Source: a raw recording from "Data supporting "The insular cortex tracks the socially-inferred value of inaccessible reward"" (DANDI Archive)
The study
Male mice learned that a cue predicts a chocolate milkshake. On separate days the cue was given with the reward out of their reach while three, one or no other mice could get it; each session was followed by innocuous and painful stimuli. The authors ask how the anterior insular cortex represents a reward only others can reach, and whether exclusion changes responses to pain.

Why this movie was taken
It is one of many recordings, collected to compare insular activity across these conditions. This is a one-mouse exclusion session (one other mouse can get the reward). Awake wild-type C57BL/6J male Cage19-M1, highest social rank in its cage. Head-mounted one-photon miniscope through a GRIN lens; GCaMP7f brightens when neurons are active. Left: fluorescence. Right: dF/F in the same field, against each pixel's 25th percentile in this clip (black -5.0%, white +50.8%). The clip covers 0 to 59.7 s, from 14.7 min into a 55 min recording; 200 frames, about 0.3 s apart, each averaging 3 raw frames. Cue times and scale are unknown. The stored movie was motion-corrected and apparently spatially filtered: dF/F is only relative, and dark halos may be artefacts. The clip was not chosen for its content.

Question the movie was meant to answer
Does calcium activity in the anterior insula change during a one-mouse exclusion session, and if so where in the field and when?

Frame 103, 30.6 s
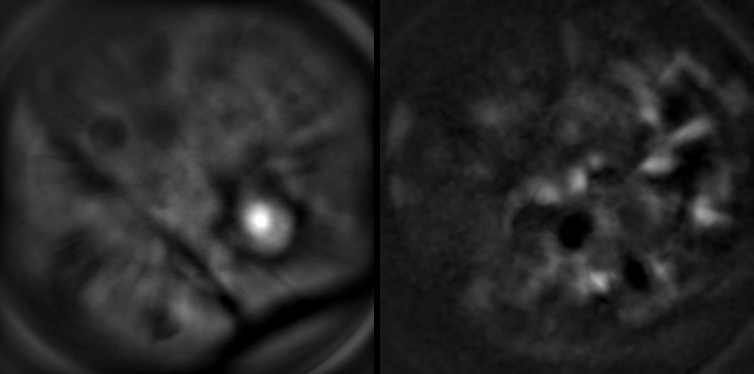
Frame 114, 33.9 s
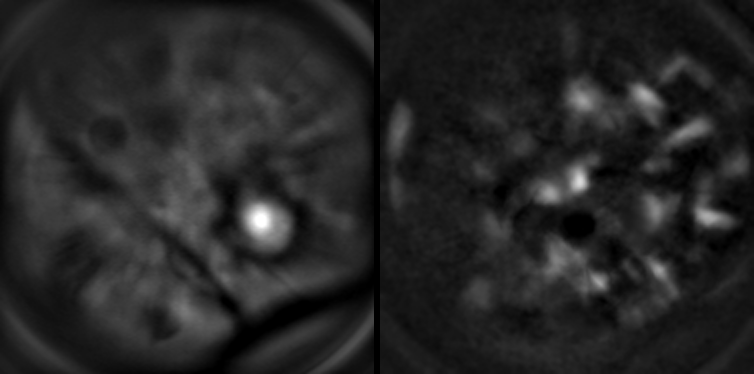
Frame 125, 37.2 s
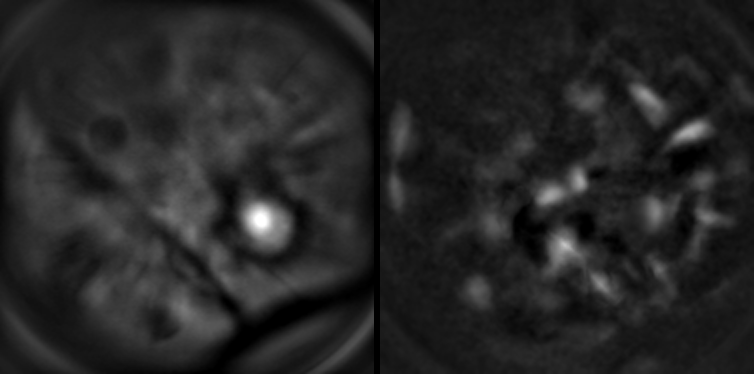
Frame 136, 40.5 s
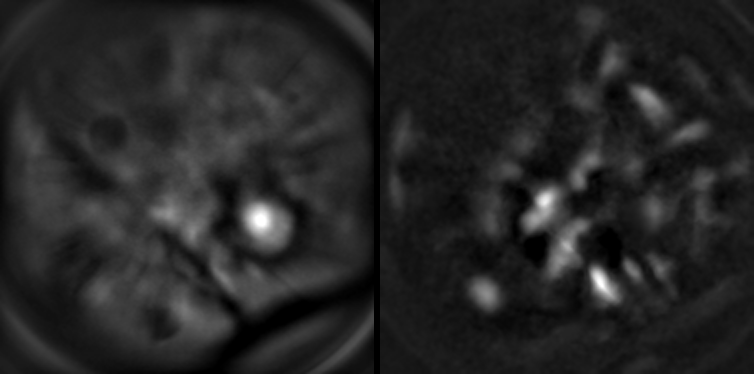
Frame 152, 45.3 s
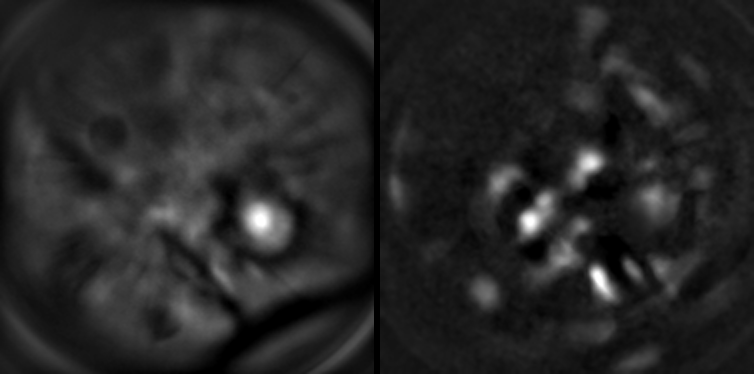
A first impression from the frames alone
Activity peaks step through a chain of about five adjoining sources in one direction over roughly 27 s. The notes describe these as separate neighbour hand-overs, but together they form an ordered path. A small central source peaks near 28.5 s, the cell beside it near 33.9 s, its left-hand neighbour near 40.5 s, the cell below-left of that around 45-48 s, and a source at the vessel edge near 53-55.5 s. Each site adjoins the last, the order does not reverse, and the steps are about 5-8 s. Successive members are lit together during hand-over (visible as two-lobed shapes at 40.5-45.9 s and 52.8-54.3 s). Synapses act in milliseconds, so simple cell-to-cell relay does not explain the delay. Possible causes are a very slow local recruitment process (neuromodulator, ion or volume signal), a slow sequence in the local circuit, calcium spreading along one large structure, or a slow focal shift sweeping across fixed cells. I chose the path after seeing the data, so chance ordering among many sources is a serious alternative.

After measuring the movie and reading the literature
Apparent stepping activity path could be chance
In one one-minute clip from one mouse, five neighbouring spots in the insular cortex peak one after another over about 27 seconds, but two start almost together, the first two light up again late, and time-scrambled data contain a comparable chain in about a quarter of cases, so spread from spot to spot is not shown.

What cannot be tested comes first: whether this order recurs in the 55-minute recording, whether it survives CNMF-E on unfiltered data, and whether it follows behaviour. One test also came out against my reading, as given below.

The clip shows the anterior insula of an awake mouse, with several dozen spots each brightening for about ten seconds. The question was whether activity creeps from spot to spot.

Seen: one path, five of five sites peaking in order at 28.5, 33.6, 40.5, 46.5 and 55.8 s. Valleys separate the first four, and a dark vessel line separates the last two. Half-rise times keep the same order, which favours the first reader. Local image shifts are at most a quarter pixel against steps of 11-19 pixels, so lateral movement does not make the path; axial shift is unmeasured.

The claim weakens in three ways. Sites two and three begin 0.3 s apart. Sites one and two of the five fire again late, beside sites four and five, so the order holds only for first events. Off-path neighbours do not follow it (rho -0.04, n=8).

Is a cause needed? Under a strict definition with peak lags of 3-9 s the movie holds one chain of five, and 21-25% of time-shifted versions hold at least one. Onset-based tests give p=0.54 and 0.22. None of five other movies shows an excess. Against this, a window widened to 9.5 s gives five overlapping chains on two paths, p=0.03; at 10 and 11 s p is 0.05 and 0.06, and at 8 and 9 s 0.12 and 0.21. That window was set after seeing the path and is uncorrected for the definitions tried. I treat it as a reason for caution, not as a finding. A single implanted chain was detected in 72% of trials, so absence is not proved.

The filter halo darkens the fifth site while the fourth is bright, but simulated halos did not create more chains, so I no longer lean on them. Long events are usual in all six movies; overlapping hand-overs follow from that (inference).

The nearest paper opened reports slow hippocampal microwaves after synapsin-AAV GCaMP, not seen in neocortex. The source paper, in the passages read, does not discuss spatial order.

Verdict: real calcium events and a real peak order in this one clip; spread between sites, and any mechanism, untested and not needed to explain it. Chance is the likeliest account (about 70%), with shared drive next.

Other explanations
(1) Shared drive: sites fall into a few groups recruited at about 24-29, 40 and 50-53 s, without spatial travel. About 18%. For: B/C near co-onset; D rises with A's second event; B's second event overlaps E. Against: the synchrony peaks (10.2 sources rising per frame at 39.6 s, 10.8 at 56.4 s) do not exceed the 95% shuffle limit of 11.4; no cue or behaviour times.
(2) Genuine slow local spread (volume signal, or an indicator-related 'microwave'). About 7%. For: preserved half-rise order, p=0.03 at the 9.5 s window, AAV1-syn-jGCaMP7f used, and very roughly 7 um/s if the disc is about 600 um wide (inference, scale unrecorded), within the 5-25 um/s of hippocampal microwaves. Against: off-path neighbours unordered and activity centre of mass not advancing; published microwaves are 200-300 um fronts, not seen in neocortex.
(3) Calcium spreading along one large structure. About 2%. Against: valleys, dark vessel line between D and E, A and B firing again separately.
(4) Focal shift or registration. About 3%. Against: at most 0.25 px lateral shift. Axial shift was not measured, so it is not excluded.

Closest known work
Nearest: PMC11265795 (opened, passages read): hippocampal Ca2+ microwaves after AAV-syn GCaMP, slow recruitment of neighbours at 5-25 um/s with plateau-like activity. Same: promoter, indicator family, plateaus, rough speed. Differs: hippocampus, 200-300 um fronts, not seen in neocortex. Left as new if the path were real: single-file slow recruitment in insular cortex; it is not established.
PMC10781645 (opened, passages read): minute-scale entorhinal sequences; recurring and population-wide, with order unrelated to anatomical distance and none in visual cortex.
PMC5871355 (opened, passages read): CNMF-E; overlap and background make ROI traces of adjoining spots hard to separate.
PMC6510340 and PMC11634065 (not opened; abstracts): sequences in motor and prefrontal cortex, with no adjacent-cell spread in the text shown.

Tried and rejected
Kymographs in dF/F and raw fluorescence. Gaussian/DoG unmixing: best R2 0.70, and A/A2 not reliably separated, so A's unmixed trace was not used. Chain tests with circular-shift nulls under several definitions; the permutation null in a check also gave no excess (main p=0.23 for count). Time-reversed counts are identical by construction and are not evidence. Halo as a maker of chains: not supported by simulation. Field-wide synchrony: suggestive only. Searches for slow neighbour-to-neighbour cortical spread gave no match.
Projection, averaging, excerpting: three-frame averaging (0.3 s) is too fine to create 5 s steps. The dF/F baseline is fixed per pixel, so it cannot reorder peaks, and the order also shows in F minus its 25th percentile. One-photon imaging collapses depth, so adjacency in the image need not mean adjacency in tissue. The one-minute excerpt hides whether the order recurs and clips E's event at the end.

